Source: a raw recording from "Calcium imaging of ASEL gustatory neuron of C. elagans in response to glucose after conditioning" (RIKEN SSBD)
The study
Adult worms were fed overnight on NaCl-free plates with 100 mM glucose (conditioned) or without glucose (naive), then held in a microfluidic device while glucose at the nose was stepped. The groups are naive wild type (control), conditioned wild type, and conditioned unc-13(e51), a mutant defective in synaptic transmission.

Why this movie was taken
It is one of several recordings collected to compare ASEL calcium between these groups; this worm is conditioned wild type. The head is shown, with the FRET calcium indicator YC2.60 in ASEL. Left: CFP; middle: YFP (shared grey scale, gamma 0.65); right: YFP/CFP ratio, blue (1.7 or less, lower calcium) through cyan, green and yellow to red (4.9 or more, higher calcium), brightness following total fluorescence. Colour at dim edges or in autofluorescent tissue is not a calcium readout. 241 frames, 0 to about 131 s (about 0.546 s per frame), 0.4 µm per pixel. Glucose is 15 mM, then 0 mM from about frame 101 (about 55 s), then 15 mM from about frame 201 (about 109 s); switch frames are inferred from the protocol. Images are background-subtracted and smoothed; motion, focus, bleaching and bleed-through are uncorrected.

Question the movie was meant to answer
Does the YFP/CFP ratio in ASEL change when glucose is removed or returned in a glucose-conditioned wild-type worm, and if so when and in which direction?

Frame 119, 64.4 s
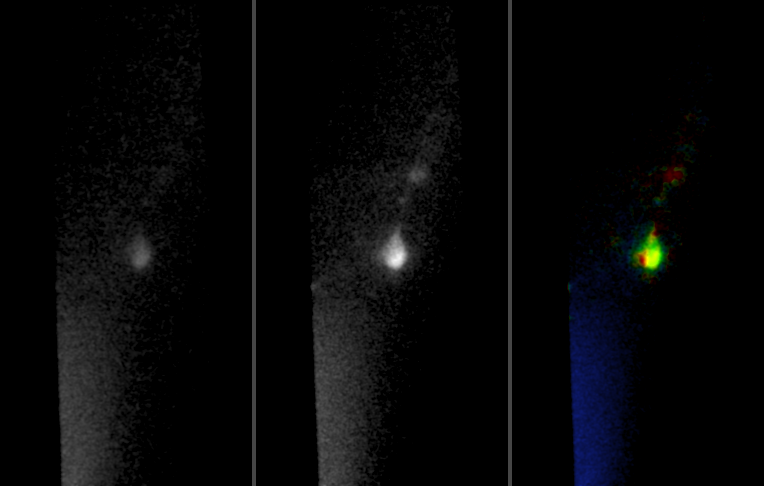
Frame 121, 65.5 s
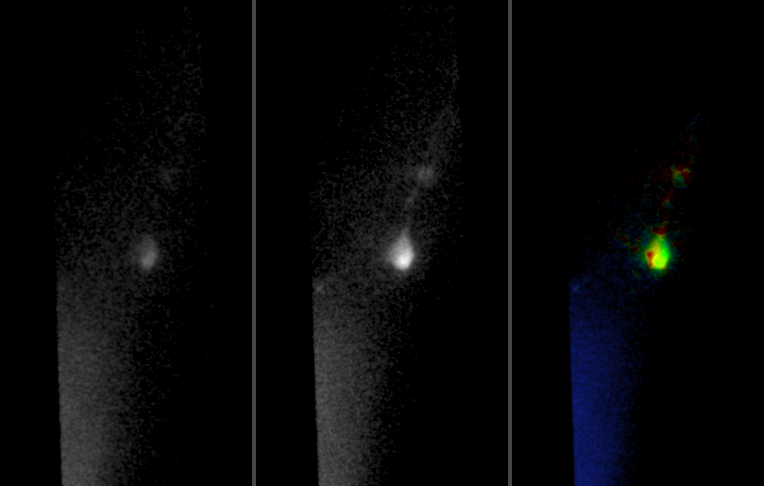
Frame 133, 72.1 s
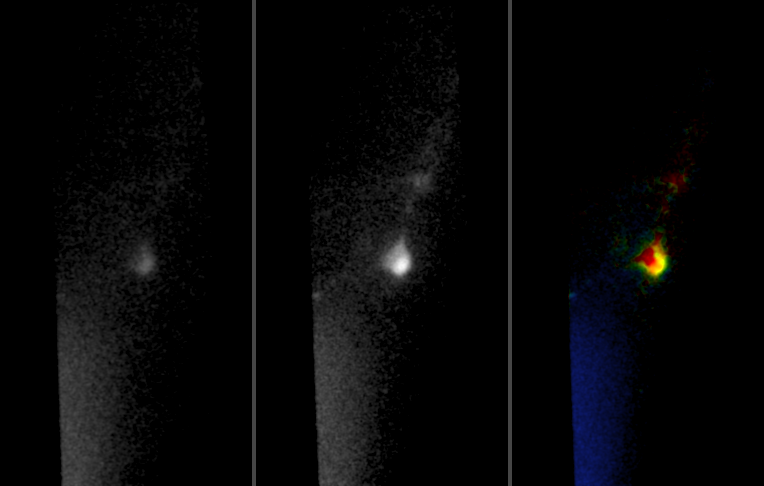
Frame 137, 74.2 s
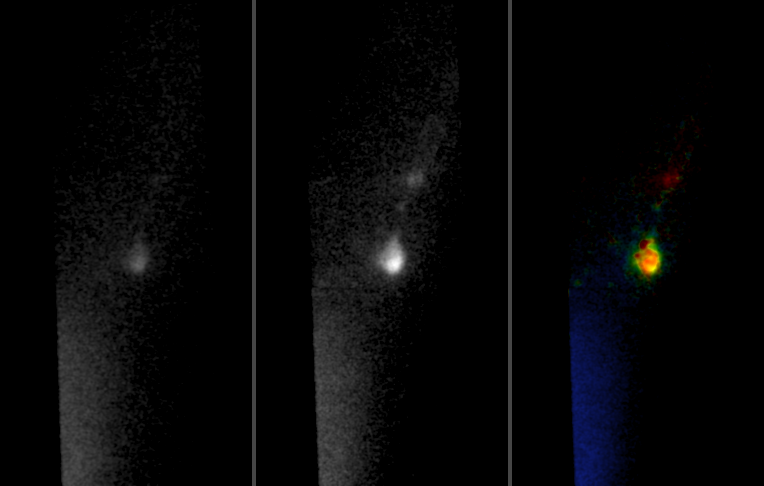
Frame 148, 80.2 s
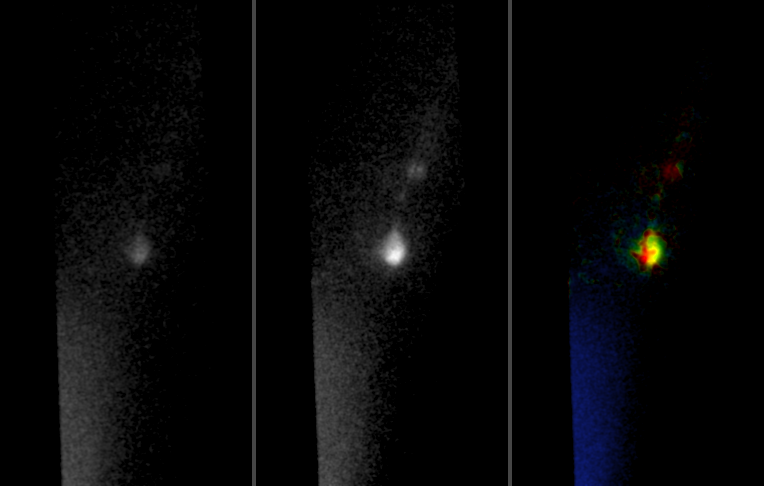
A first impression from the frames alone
ASEL behaves as a sustained OFF cell for glucose, opposite in sign to its NaCl ON response. Frames: the soma ratio stays at 2.1 to 2.5 late in 15 mM glucose. It leaves that range between 54.6 and 55.1 s, reaches about 4.9 by 57.3 s, stays mostly at 4 to 4.5 for over 50 s without glucose, and falls to about 2.3 within 8 s of the inferred return. CFP and YFP move reciprocally while the gut-like tissue stays flat. Known: ASEL is excited by rising NaCl. Inference: glucose may tonically suppress ASEL, or its absence may recruit an excitatory input, so activity would report glucose absence and not a concentration increase. The notes say two naive worms also rise at removal, so conditioning may tune the response without creating it. A small osmotic change at the switch is the main rival.

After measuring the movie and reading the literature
Worm taste neuron turns on when glucose disappears
A worm taste neuron known for reacting to rising salt raised its calcium after glucose was taken away in all six worms examined, which is the published result of the study that very probably produced these movies.

Two tests this claim needs could not be run: a mock or osmolarity-only switch, and sodium steps in the same worm. No such movie is in the set, so cause, mechanism and the sign contrast with sodium are untested here.

What is seen is clear. In this conditioned worm the ASEL soma ratio is about 2.3 late in 15 mM glucose, rises between frames 101 and 102, peaks at 5.2 by frame 106, averages 4.1-4.7 without glucose and is back to 2.4 by frame 216. CFP falls as YFP rises, gut-like tissue stays flat and the soma hardly moves. Focus, bleaching, smoothing and display scaling do not explain opposite steps in two channels.

The rise repeats: in 6 of 6 movies, conditioned, naive and unc-13, the change at removal exceeds every change before it. One unc-13 worm is late (frame 108), and its CFP does not fall at first, so movement partly confounds it. Two worms moved more than usual around the switch, most of all naiveWT_1; three that hardly moved rose strongly.

The word 'sustained' must be narrowed. The last glucose-free frames are above baseline in 6 of 6, but only slightly in naive worms. naiveWT_7 loses most of its rise before glucose returns, condWT_11 repeatedly drops to baseline, and the main worm dips to about 3. The fall at return is steeper than any earlier glucose-free fall in only 3 of 6. The main movie is one of those three. A conditioning effect cannot be judged from two worms per group: 1.81 and 1.29 against 1.28-1.37 times baseline.

The interpretation is thus partly supported. A response to glucose decrease is well supported. Tonic suppression by glucose, or a continuous report of its absence, is not shown; decay before return favours an adapting response in some worms. Fast synaptic drive is unlikely, since unc-13 worms respond (2 of 2 here, and in print). An osmotic cause is made less likely by buffer adjusted to 350 mOsm with glycerol, though separate matching of the glucose-free buffer is not stated.

None of the main claim is new. PMC10503759, opened, reports that ASEL is activated by glucose decrease, stays high on average, drops on return, stays higher after conditioning, and responds in unc-13, with ASER silent. It says outright that glucose and sodium activate ASEL in opposite directions. Its Fig 2C caption describes this experiment. The link to the record is inferred from name, groups and protocol, because strain and archive names were not found in the text. What remains unreported in the passages read is variability between worms, too few here to build on. This is a correct rediscovery and scores low.

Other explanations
1) Osmotic step. The deciding test, an osmolarity-only switch, is not available. Methods adjust the imaging buffer to 350 mOsm with glycerol but do not say separately that the 0 mM buffer was matched. About 5%.
2) Flow or mechanical effect of switching. The deciding mock switch is not available. For: in naiveWT_1 the bodies moved 12.5-14.8 px over frames 98-106 against a typical 6 px, and 6.7 vs 4.5 px in unc13_9. Against: main, condWT_11 and naiveWT_7 moved only 1.0-2.2 px and rose strongly; the main movie falls, not rises, at the second switch. About 3%.
3) Focus, motion, bleaching or display. Against: opposite CFP/YFP changes at removal in 5 of 6 movies (CFP -9 to -40%, YFP +10 to +21%). Exception: unc13_4, where CFP rose 2% with YFP +16%, so its first rise is partly confounded by movement (frame-to-frame C and Y changes correlated +0.89 in a check, under the tracker that failed). About 1% for the main movie.
4) Synaptic excitatory input recruited by glucose absence. Against: unc-13 worms respond. About 4%; peptide modulation remains open.
5) Spontaneous activity. condWT_11 and the main movie do fluctuate without a switch (condWT_11 reaches 3.63 before removal, and 40% of its glucose-free frames lie below that). Against: in 6 of 6 movies the rise at removal exceeds every pre-switch change. <1% for the rise; a fair rival for the dips and for individual falls near return.

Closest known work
PMC10503759 - opened. Same: neuron, indicator, protocol, direction, sustained average course, opposite sign to Na+, conditioning effect, unc-13 test. Differs: group averages; the passages I read do not discuss dips within the 0 mM period, worms whose calcium falls before return, or a late unc-13 onset, and do not name a receptor. Left as new: nothing of the finding's main claim; only that per-worm variability, which 6 worms cannot establish as a phenomenon. PMC6401061, PMC8429449, PMC6333676 - not opened, abstracts only: ASE responses to NaCl, not glucose.

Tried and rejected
Import failure. First tracker crashed on unc13_4; the second lost its soma at about frames 138-172. Re-tracking kept soma YFP above 484, with one 68 px jump at frame 138 that roughly agrees with the soma position seen at frame 150; this worm's values are still the least certain. First gut box lay on background and was replaced. naiveWT_1 has two labelled bodies; both rise, and which is ASEL was not determined. My earlier draft said the step test covered all movies' falls and omitted the movement in naiveWT_1; a check corrects this. Projection, averaging, excerpting: the movies are described as split-view camera frames, not projections or averages over worms; alignment, background subtraction and smoothing were applied, and 8-bit display values with YFP clipping were used here, none of which gives opposite channel steps at the switch. The six movies are a selection of the study's animals, so counts here are not population rates. Searches 17, 18, 23, 24, 29 found no other glucose-ASEL report.

